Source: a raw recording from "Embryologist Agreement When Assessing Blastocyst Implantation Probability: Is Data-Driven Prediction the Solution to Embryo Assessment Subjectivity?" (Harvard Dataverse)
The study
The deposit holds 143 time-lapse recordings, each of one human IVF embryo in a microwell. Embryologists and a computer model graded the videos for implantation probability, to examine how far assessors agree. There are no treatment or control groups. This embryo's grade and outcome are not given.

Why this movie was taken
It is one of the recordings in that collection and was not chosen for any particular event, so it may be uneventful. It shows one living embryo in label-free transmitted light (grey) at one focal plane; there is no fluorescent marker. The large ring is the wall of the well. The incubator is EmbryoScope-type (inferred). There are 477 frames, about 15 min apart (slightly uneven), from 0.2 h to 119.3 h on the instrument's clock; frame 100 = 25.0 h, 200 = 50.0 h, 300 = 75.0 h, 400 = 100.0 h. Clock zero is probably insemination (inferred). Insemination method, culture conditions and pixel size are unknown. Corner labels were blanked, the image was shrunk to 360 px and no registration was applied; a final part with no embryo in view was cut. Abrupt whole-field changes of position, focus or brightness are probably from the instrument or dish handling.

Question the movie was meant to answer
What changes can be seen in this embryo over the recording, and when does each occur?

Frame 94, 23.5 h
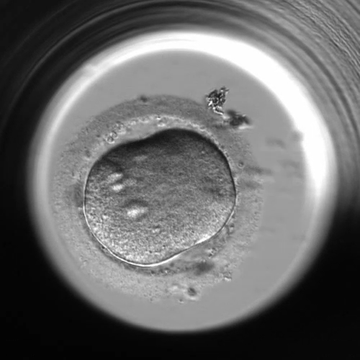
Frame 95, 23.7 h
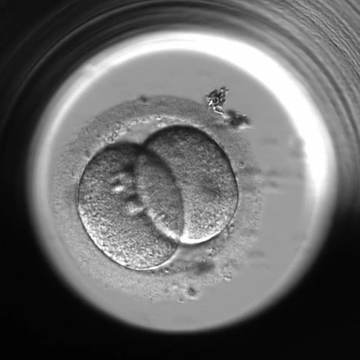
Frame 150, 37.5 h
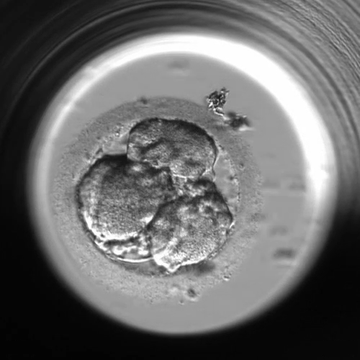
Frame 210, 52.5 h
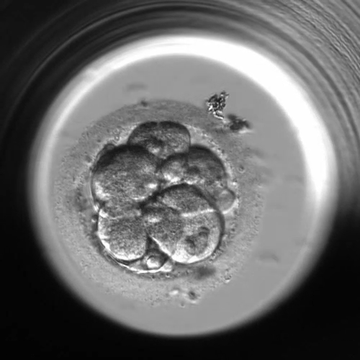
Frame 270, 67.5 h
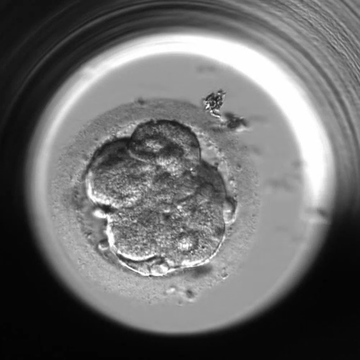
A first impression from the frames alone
Divisions and loosening episodes fall on one rough 13–16 h beat, with one beat showing no division. Seen: cleavage near 23.5–23.7 h, 36.0–37.3 h and 49–53.8 h, loosening at 66–68 h, loosening with division at 79.3–82.5 h, and loosening again at 94.5–99.5 h. The spacing is roughly 13–16 h throughout. At 66–68 h the contacts open and cells round as they do before mitosis, yet the same large cells occupy the same places at 64.8 and 71.5 h. Inference: a cell-cycle-linked contractility or adhesion rhythm may continue when no division is visible. A hidden division, failed cytokinesis giving binucleate cells, or an uncoupled cortical oscillation could explain the silent beat. With so few events, the regular spacing may be chance.

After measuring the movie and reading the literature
Missing division beat is a slow rearrangement
This human embryo divided in rounds, but the supposed "beat without division" at 66–68 hours was a gradual, lasting separation of neighbouring cells during a long eight-cell stage, with no pulse detected.

Two tests the claim needs could not be run: counting nuclei, and seeing through depth. One that could be run came out against it: the 66–68 h episode is not a pulse.

A human embryo cleaves in rounds, its contacts loosening as cells round up. Five of the six claimed episodes are clear peaks of motion, at 24.0, 37.0, 49.2, 81.3 and 97.8 h; division is visible in four and loosening in the fifth.

The sixth differs. A cleft opens on the left at about 66 h and internal contours sharpen near 68 h. But motion begins to rise at about 63 h and stays raised. A step or ramp fits better than a pulse, whereas the same test finds a pulse in two of two siblings that divide at that hour. The cleft stays open for about ten hours, until the embryo compacts.

Four of about eight cells can be followed; none forms a daughter pair at 66–68 h. One cell at 81 h is still 8-cell sized, and the top cell divides then. The remaining cells are unresolved, so hidden divisions of some cells remain possible.

One result went against my first reading. The upper-left cell rounds at about 73 h and changes abruptly at 74 h, with an extra lobe. This may be a single early division, so the quiet period is 20 or 25 h, not securely 25. Spacing of all six events is more regular than chance (CV 0.17), but that depends on counting the disputed event; without it the CV is 0.50. Two siblings show similar spacing from ordinary division rounds (CV 0.18, 0.21). None of three siblings has a division-free beat, and the fragmented one is irregular.

The simplest account is a long 8-cell stage with gradual rearrangement before compaction. The nearest paper, PMC5081708, reports fourth cycles lengthened and variable, with mean quiet periods of about 12–21 h. What is left as new is one embryo's slow cleft opening, which needs no rhythm. Mouse cortical waves run at about 80 s and pause in mitosis, so they are no precedent. Failed division is possible but rests on timing alone; slippage was 2 of 223 divisions in human blastocysts.

Drift, repeated frames and brightness jumps are excluded. The single focal plane could hide divisions but could not create the cleft. The source paper could not be read. Nuclear labelling in research embryos would decide whether any cell entered mitosis.

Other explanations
(1) Asynchronous division of one or a few cells, hidden at 66–70 h or at 74 h. For: contours near 68 h, local changes at 67.5 and 69.0 h, abrupt upper-left change at 74 h. Against: no daughter pair at 66–68 h in 0 of 4 followed cells. About 20%.

(2) Skipped round (mitotic slippage or failed cytokinesis). For: 8-cell-sized cell at 81 h; sibling rounds at that hour. Against: no furrow opening and regressing seen; slippage was 2 of 223 divisions in human blastocysts, a later stage. Nuclei not visible. About 7%.

(3) Division-independent cortical or adhesion rhythm near 14 h. For: interval CV 0.17 if 67.5 h is counted. Against: no relaxing pulse, 0 of 3 siblings. Mouse cortical waves have a period of about 80 s and pause in mitosis. About 3%.

(4) Instrument or processing artefact. Drift at most 0.6 px per frame, no duplicate frames, background brightness and sharpness steady (debris sharpness falls 24.2 to 21.4). Movie compression and the single focal plane could blur contours but not open a cleft. About 5%.

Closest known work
PMC5081708 (opened), nearest: human time-lapse to 16 cells. Same: division rounds separated by quiet periods, with a lengthened and variable fourth cycle. Differs: no loosening without division in the passages read. Left as new: only one embryo's gradual cleft opening in a long 8-cell stage.

PMC8982894 (opened): mouse periodic cortical waves, about 80 s; different time scale and species.

PMC7618924 (opened): human blastocysts, interphase about 18 h, slippage 2 of 223; later stage.

PMC7571684 (opened): fourth division order and inner cell mass; no loosening rhythm in passages read.

PMC10772106 (not opened): incomplete morula compaction in time-lapse.

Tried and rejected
Outline solidity: segmentation failed, curve discarded. Nuclear count: not resolvable. Interval-regularity null: circular, because it depends on counting 67.5 h, so not used as support. Trophectoderm cell number as a ploidy test: blastocysts differ in age and focus, not used. My first statement that block-wise motion held only scattered weak hits was wrong: a compact 74 h change is present. I also dropped 'no full round is hidden': only 4 of about 8 cells could be followed. Searches found no report of a division-free loosening beat.

